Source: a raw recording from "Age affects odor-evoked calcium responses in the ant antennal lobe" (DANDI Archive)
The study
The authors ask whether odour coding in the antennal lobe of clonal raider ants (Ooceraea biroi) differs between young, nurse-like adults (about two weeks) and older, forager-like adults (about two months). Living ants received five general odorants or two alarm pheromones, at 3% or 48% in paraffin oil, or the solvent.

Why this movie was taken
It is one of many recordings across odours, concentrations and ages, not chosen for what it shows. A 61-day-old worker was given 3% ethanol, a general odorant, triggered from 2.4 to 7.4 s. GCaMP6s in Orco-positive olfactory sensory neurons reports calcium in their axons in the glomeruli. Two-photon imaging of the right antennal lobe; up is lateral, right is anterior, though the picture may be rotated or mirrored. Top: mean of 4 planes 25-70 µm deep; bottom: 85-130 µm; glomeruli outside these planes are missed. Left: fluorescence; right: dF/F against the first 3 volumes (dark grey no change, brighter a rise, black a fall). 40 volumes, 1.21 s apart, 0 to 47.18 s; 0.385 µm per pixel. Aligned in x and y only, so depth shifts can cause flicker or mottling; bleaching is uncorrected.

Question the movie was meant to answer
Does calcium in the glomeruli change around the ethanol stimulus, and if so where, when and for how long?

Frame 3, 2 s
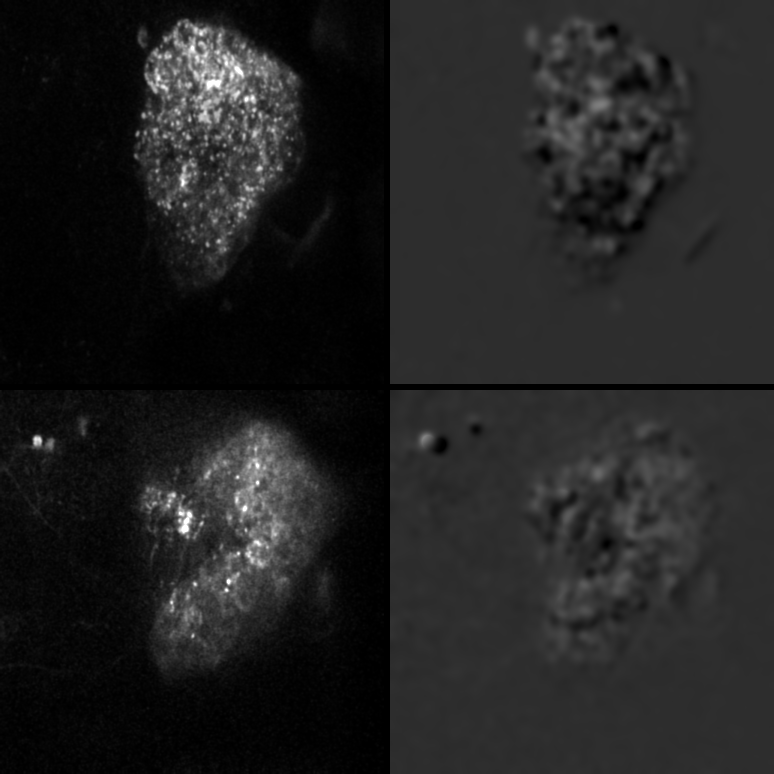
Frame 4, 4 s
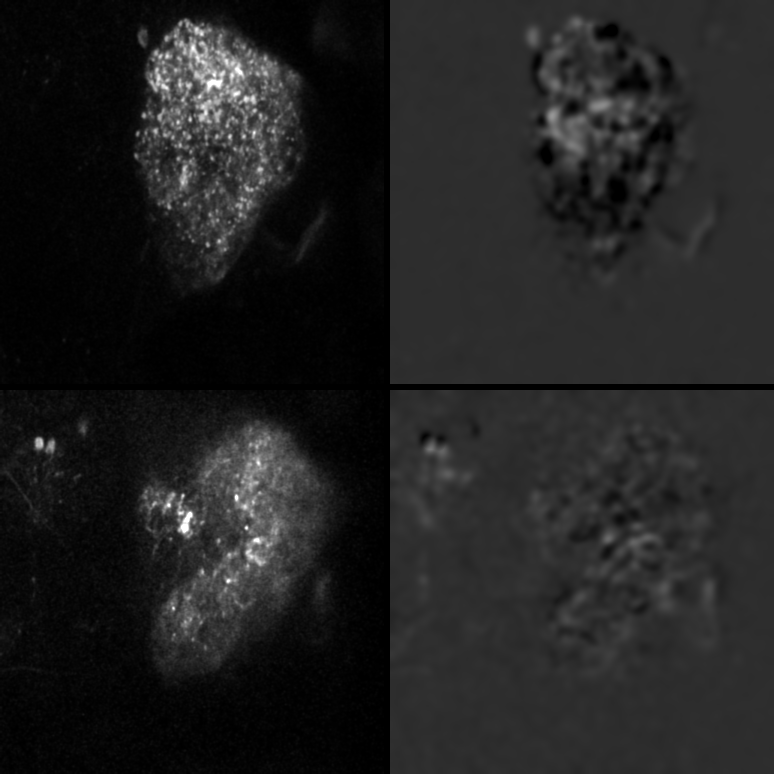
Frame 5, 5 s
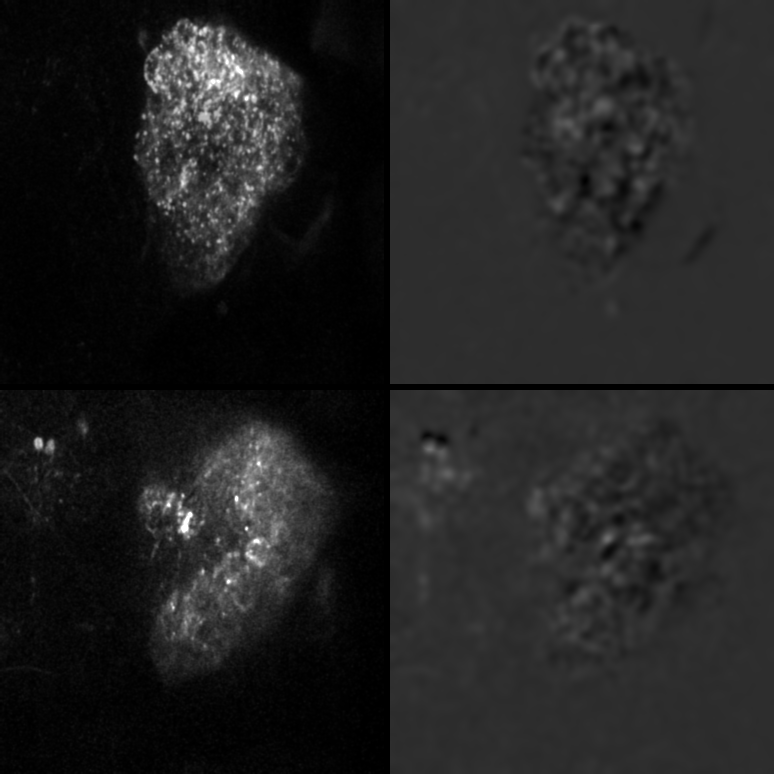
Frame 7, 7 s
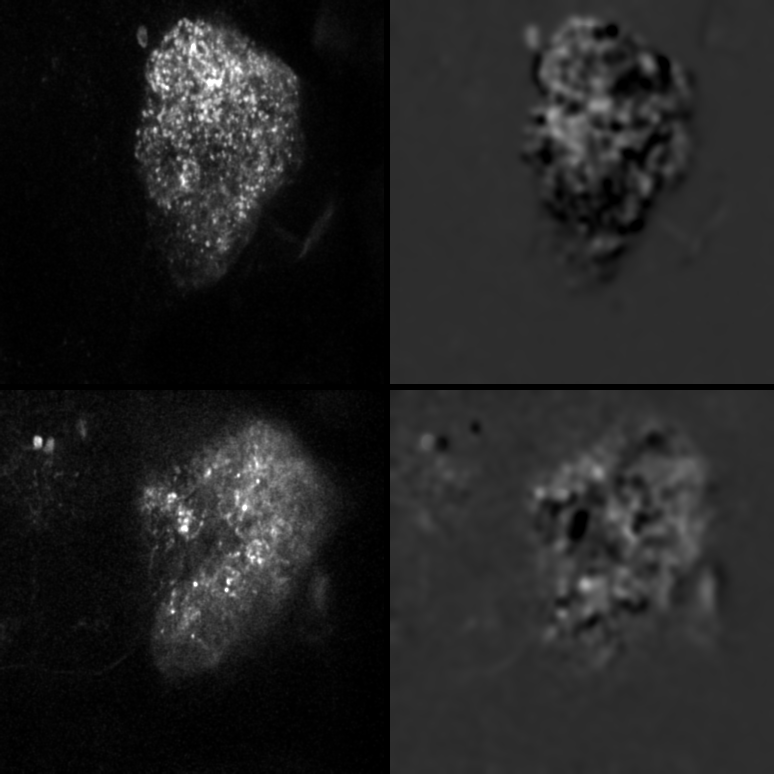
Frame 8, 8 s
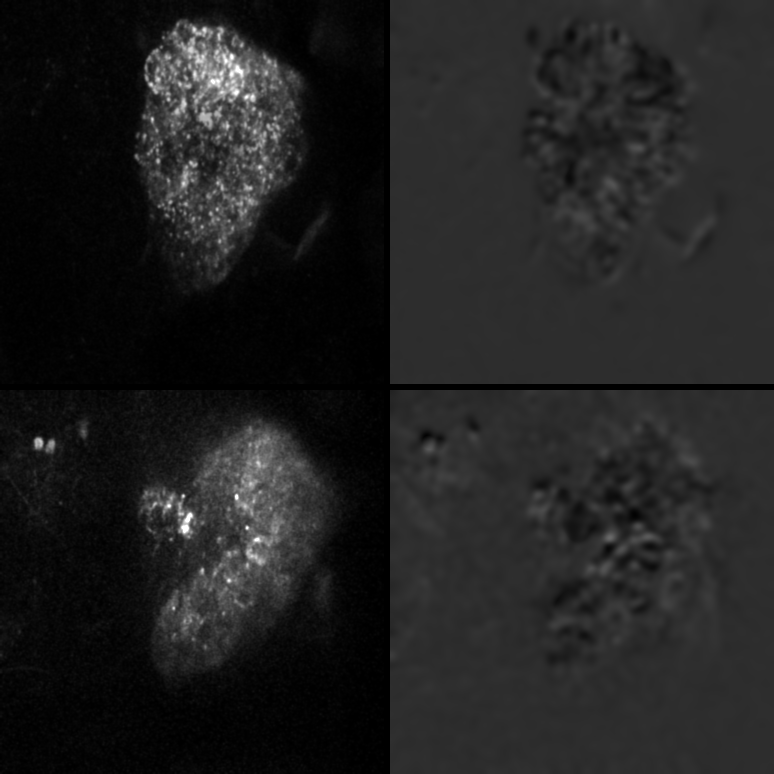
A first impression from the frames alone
Stimulus-timed calcium rise in a labelled arbor outside the glomeruli. Seen: the arbor is flat through 2 s, rises by about a third at 4 s, peaks near 40% at 5-6 s, stays raised to the end of the pulse and fades by about 11 s. No matching falls flank it. The rise continues through the return at 5 s, the shift at 7 s and the rebound at 8 s. Later excursions (19, 29-30, 33, 40, 45 s) do not reproduce it. Known: antennal Orco neurons are expected to end in glomeruli, and GCaMP6s decays over about a second or more, which fits the slow fade. Inference: these may be Orco-positive axons from another appendage, other reporter-expressing neurons, or cells sensing airflow. The summary reports that the same arbor rose in a second 3% ethanol trial of this ant but not in a 4-methyl-3-heptanol trial. That argues against a pure valve or airflow effect but does not settle it.

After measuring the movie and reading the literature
Fibres outside ant's smell-centre brighten in ethanol trials
In one ant, a few labelled nerve fibres outside the main smell centre brightened just after an ethanol puff was triggered, in both of the ethanol trials examined but not in the one alarm-scent trial; whether ethanol, a side-effect of the puff or the ant's own activity caused it has not been tested.

First the limit: no solvent trial was available, so the cause is untested, and everything positive comes from one ant.

In this 61-day-old ant, a sparse beaded arbor beside the deep antennal lobe, below two bright bodies, is faint for three volumes and brightens in one step in frame 4, just after the 3% ethanol trigger. Its unselected box rises from about 45 to 57-61 raw units through frame 7 and fades by about frames 10-12; empty background stays flat, though the surroundings brighten slightly.

The obvious artefact is a shift in depth. Frames outside the stimulus with nearly identical lobe images (r about 0.98) read 52-65 in the arbor, not 98-107, and later, larger shifts do not reproduce the rise. In the second ethanol trial of this ant the same pattern brightens at the same frame, with the box roughly doubling. There the brain also moves at frame 4, so the amplitude is less secure, but the arbor fades while the lobe stays displaced. The count is therefore 2 of 2 ethanol trials examined in one ant. With 4-methyl-3-heptanol, 0 of 1 trial shows a step, on a modest registration. In two other ants given ethanol, 0 of 2 show it, but the structure was not verified; one of those patches brightens later with no stimulus, so spontaneous activity must be kept as a rival.

The first reader's reading is partly supported: a trigger-timed signal in labelled fibres outside the glomeruli is there, while their identity and the driving cue are not shown. Ethanol vapour, a valve-related cue and arousal all remain open. Onset at frame 4 is earlier than isopropanol responses in another ant, at frames 5-6, which hints at a fast cue; but that comparison crosses ants, odours and doses, and shallow beads rise mainly from frame 5. Four-plane averaging may merge fibres at different depths and does not remove depth motion.

The source paper treats the reporter as specific to olfactory sensory neurons and analyses only the lobe. The nearest paper I opened shows, in larvae of this line, mouthpart neurons projecting through the subesophageal ganglion to the deutocerebrum, with some off-target labelling. Mosquito and beetle mouthpart Orco neurons also end outside the antennal lobe. Extra-glomerular labelling is thus unsurprising; a trigger-timed signal in it, in an adult ant, I did not find, but the line's original description could not be read.

Decisive next step: score this arbor plane by plane in all this ant's trials, above all solvent, then remove palps or antennae.

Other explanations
1) Depth shift, about 10%. Against: lobe-matched frames lack the rise, other shifts do not produce it, decay is gradual, it recurs at the same frame. For: depth is uncorrected; in the second ethanol trial the lobe's similarity to baseline falls from 0.94-0.98 to 0.84 at exactly frame 4, and the smooth neurite is faint in that trial during the event, so its larger amplitude may be part depth. There the arbor nevertheless fades from 221 to 64 while the lobe stays displaced near 0.85.
2) Valve, airflow or pressure cue, about 25%. For: early onset; the brain moves at frame 4 in the second trial. Against: total airflow is described as constant and there is no step in 1 of 1 alarm-scent trial. The authors' solvent pre-check concerned baseline fluorescence in general, not this arbor.
3) Arousal or movement-linked activity, about 17%. For: the brain displacement in the second trial; a modest re-brightening at frames 37-40 of that trial (48 to 62 in the box). Against: same frame in two trials.
4) Spontaneous event by chance, about 8%. For: another ant's patch brightens by about half without a stimulus, comparable with the +35% box rise in the main movie. Against: two trials share the frame and the pattern, and neither movie has another event of that size in this arbor.
5) Scattered light from the lobe: against - sharp beads and little lobe change in main; it may explain the small diffuse component.

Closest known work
Nearest, opened: PMC13692247. Same: Orco-GCaMP6s in clonal raider ants labels neurons outside the antennal pathway, from maxilla and labium through the subesophageal ganglion to the deutocerebrum, with some off-target cells. Differs: larvae, anatomy only. What is left as new: a trigger-timed brightening in extra-glomerular fibres of an adult, in 1 ant.
PMC5063964 (opened): Anopheles labellar Orco neurons innervate the subesophageal zone; anatomy only.
PMC10043995 (opened) and PMC5067906 (abstract only): beetle palp olfactory neurons end outside the antennal lobe; anatomy.
PMC8691435 (opened at passages): clean air pulses activate honeybee glomeruli, and Johnston's organ neurons go to the dorsal lobe; supports the mechanical rival, but recorded in glomeruli.
PMC11265976 (opened): same data, glomeruli only.
PMC13733831 (only about 2,000 characters available and keyword search gave no match; abstract opening): spontaneous activity in developing ant OSNs.

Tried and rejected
Depth or focus as the main cause: lobe-image matching, with shift and similarity traces, argues against it in main but is weaker in the second trial. XY shift: at most 0.5 px in main. Bleaching gives only the slow fall. Paired bodies as responding somata: changes look like focus, no claim. Misregistration as the reason for no rise with 4-methyl-3-heptanol: shift scan, no rise; template matching on its stimulus frames failed (r 0.14), and the registration rests on a modest late-frame match (r 0.34).
Projection and averaging: each panel is the mean of 4 planes 15 um apart, taken from 33. This could merge fibres from different depths into one apparent arbor, and can hide or create changes when a fibre moves between sampled planes; it would not by itself explain the same onset twice without the same rise in lobe-matched frames. Smoothing, resizing and the 8-bit gamma display, which I inverted, affect amplitude rather than timing. All 40 volumes are shown, so time selection within the movie is not the cause; the choice of this observation and of the available movies is selective.
Homologous structures in two other ants: position only, weak evidence. Latency comparison crosses ant, age, odour and dose.

